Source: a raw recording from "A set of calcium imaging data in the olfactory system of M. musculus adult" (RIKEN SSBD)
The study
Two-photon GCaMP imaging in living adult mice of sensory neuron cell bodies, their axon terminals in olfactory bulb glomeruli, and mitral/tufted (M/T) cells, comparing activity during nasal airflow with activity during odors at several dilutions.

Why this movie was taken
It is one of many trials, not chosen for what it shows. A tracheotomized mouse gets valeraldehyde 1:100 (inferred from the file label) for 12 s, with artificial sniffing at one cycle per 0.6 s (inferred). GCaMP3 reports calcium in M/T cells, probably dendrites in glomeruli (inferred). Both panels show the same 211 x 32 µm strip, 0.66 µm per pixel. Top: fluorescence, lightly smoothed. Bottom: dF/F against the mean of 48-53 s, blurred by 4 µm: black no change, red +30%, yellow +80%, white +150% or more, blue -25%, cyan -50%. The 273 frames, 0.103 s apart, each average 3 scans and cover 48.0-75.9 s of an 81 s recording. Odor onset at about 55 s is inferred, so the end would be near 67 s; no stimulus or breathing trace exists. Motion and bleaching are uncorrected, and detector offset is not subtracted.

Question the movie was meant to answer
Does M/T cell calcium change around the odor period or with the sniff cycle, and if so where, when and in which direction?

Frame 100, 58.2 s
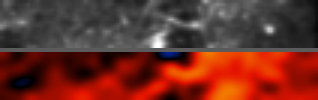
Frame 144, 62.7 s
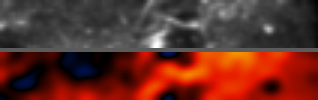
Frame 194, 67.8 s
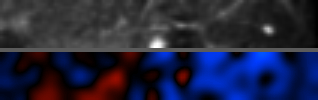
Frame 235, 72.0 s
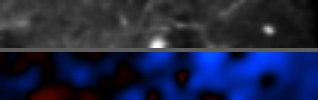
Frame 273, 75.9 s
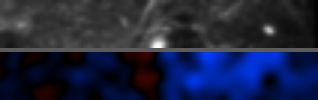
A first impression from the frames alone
The airflow rhythm is lost from the first sniff after odor in one territory, while a nearby process still follows it. Seen: after the last odor crest near 66.8 s, the crest due near 67.4 s is missing. The territory's 0.6 s swing stays near 1% until about 72.6 s, against 5-6% before odor. The oblique process keeps cycling by about 5%, and the upper part of the kymograph still shows crests and lows, so artificial sniffing continued. Inference: the failure is present at the first clean sniff, so it was probably built up during odor rather than developing afterwards. That would fit cross-adaptation, in which odor uses up the sensory neurons' response to airflow itself; in other mice airflow responses arise partly in mechanosensitive sensory neurons. Inhibition confined to this glomerulus, or afterhyperpolarization of its M/T cells, remains possible. If it is cross-adaptation, a glomerulus would lose its airflow timing signal just after a strong odor.

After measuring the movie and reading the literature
Strong odor briefly silences a region's airflow rhythm
In 4 of 4 trials of one field, after 12 s of a strong odor a patch of mouse olfactory bulb goes quiet and almost stops following the rhythm of airflow through the nose, then partly recovers over about 8 s, while a process beside it keeps most of its rhythm; the cause was not tested.

Untested first: sensory axons, other odors, dilutions and odor-free trials could not be opened, so neither the cause nor its specificity to odor-driven glomeruli is established. What follows is 4 of 4 trials of one field, probably one mouse.

Before odor, M/T cell neuropil on the right half of the strip pulses once per artificial sniff, by about 7-15% of resting fluorescence. During valeraldehyde the pulses grow on a raised level. When odor ends near 67 s, fluorescence falls within about a second to roughly 0.7 of its pre-odor level and the pulse nearly disappears. In the lower neuropil it drops from 8.8-10.8% to 1.1-1.7% over 67.6-70.0 s, against 0.1-1.5% at non-sniff frequencies and a minimum of 7.0% in any pre-odor window of equal length. No clear crest appears at the next time predicted from the odor-period rhythm. An oblique process at the border keeps 57-78% of its rhythm at 0.600-0.604 s, so sniffing had not stopped. It is nevertheless reduced in 4/4.

The first reader was right about the missing rhythm but overstated its uniformity. Lower and right parts regain about half to 70% by 72-76 s; only the upper neuropil stays nearly silent longer.

Rhythm and mean fall together, which suggests a shared airflow-driven source (inference). In the lower neuropil amplitude then at least doubles while the mean stays at 0.70-0.73, 4/4, which argues against a simple detection floor, though GCaMP3 nonlinearity probably exaggerates the loss. Motion, bleaching, averaging of 3 scans and excerpting do not explain a local, repeated change, but the excerpt ends before full recovery.

Because the loss is present at the first expected clean crest, it probably built up during odor. Sensory adaptation is favored, not shown: habituation after prolonged odor is peripheral in PMC4585128, and M/T suppression is usually matched by lower glutamate input in PMC8059884. Against it, retained rhythm does not depend on odor-response size within the territory, and published recovery is slower. M/T afterhyperpolarization or local inhibition would look the same.

The returning rhythm leads the oblique process by 112-154 ms at 70-72.4 s against 50-56 ms before odor in the lower neuropil (4/4 separated); the right part separates in 2/4.

Nearest known work is PMC4585128. What remains new is that the affected response is to clean airflow, at the first clean sniff. The probable source, Iwata et al. 2017, could not be read and may plot it. The decisive test is imaging sensory axons at odor offset.

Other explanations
1. Post-odor inhibition or afterhyperpolarization of this glomerulus's M/T cells (0.33). For: undershoot to about 0.7 of baseline; locality; recovery in seconds. Against: nothing decisive in the movie; glutamate imaging found little evidence for pure M/T suppression by inhibition, but mostly during odor.
2. GCaMP3 low-calcium insensitivity hiding a persisting rhythm (0.15 as main cause, likely a contributor). For: mean and rhythm fall together; supralinear indicator (established knowledge). Against: in the lower neuropil the mean is 0.70-0.72 at 67.6-70 s and 0.70-0.73 at 70-72.4 s, while amplitude rises 2.0- to 4.0-fold, 4/4. This weakens, but does not exclude, a floor acting on troughs.
3. Airflow changed at odor offset (0.05). Against: oblique rhythm persists at 0.600-0.604 s. For: the oblique process also drops 22-43%, so a partial flow change acting on regions of different sensitivity is not excluded; no breathing trace exists.
4. Focus shift, bleaching, motion or frame averaging (under 0.03). Against: 4/4 repeat, partial recovery in seconds, left region near baseline mean, small motion.
5. Lingering odor acting at the receptors (about 0.02): not tested.

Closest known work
Nearest: PMC4585128 (opened): after 30 s odor, glomerular odor responses are reduced for minutes, with cross-habituation to a similar odor; nerve stimulation spared, so peripheral. Same: reduced glomerular response after prolonged odor. Different, and what is left as new: the response lost here is the clean-airflow rhythm, at the first expected clean sniff, with recovery in seconds.
PMC8059884 (opened): M/T suppression usually accompanied by lowered glutamate input, OSN adaptation a listed cause; mostly during odor.
PMC13116878 (opened): basal glomerular activity partly airflow-driven; cites airflow responses in about 50% of glomeruli; no sniff rhythm just after odor in the passages read.
PMC6597857 (opened): clean-air responses taken only from the last 10 inhalations between odors, so this period was skipped.
PMC7378796 (opened): sniff-locking in OSNs and M/T cells; no post-odor loss in the passages read.
PMC5719977 (opened): M/T adaptation to a 50 s background; target was another odor.
PMC6397952 (opened): M/T responses to falling concentration depend on the previous sniff.
PMC3610170 (opened): odor-offset effects tied to sniff bursts in awake mice.
PMC3027679 (opened): flow rate and odor response; only its reference list was returned.
PMC4672005 (not opened; abstract only): adaptation resembles lower concentration. PMC4299258 (Connelly 2015): not in the open collection.

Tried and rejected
Duplicated frames and saturation: none or negligible. Motion at 0.6 s: too small after odor. Short fitting window: rejected, since same-length pre-odor windows give at least 7.0% in the lower neuropil. Off-frequency noise 0.1-1.5% in the lower neuropil, while the same fit finds 6-9% in the oblique process. Stopped sniffing: rejected by the neighbor's rhythm. Simple indicator floor: weakened.
Results against my reading: retained rhythm is uncorrelated with odor response inside the territory (rho 0.02 to -0.08), so the column gradient is dropped as support; the oblique process also falls below its pre-odor range, 4/4; the phase advance is not resolved in the first post-odor window in most cases, separates in only 2/4 for the right part, and in the upper neuropil the lead was only 4 ms in movie 21 at 67.6-70 s. Pixel correlation with undershoot was 0.39-0.49, meaning that deeper undershoot went with greater retained loss only if read with the sign of F change; pixels are not independent, so no p value is used. The left region has only about 2% pre-odor rhythm and cannot test the idea. Val_FOV3_20 is not in the list.

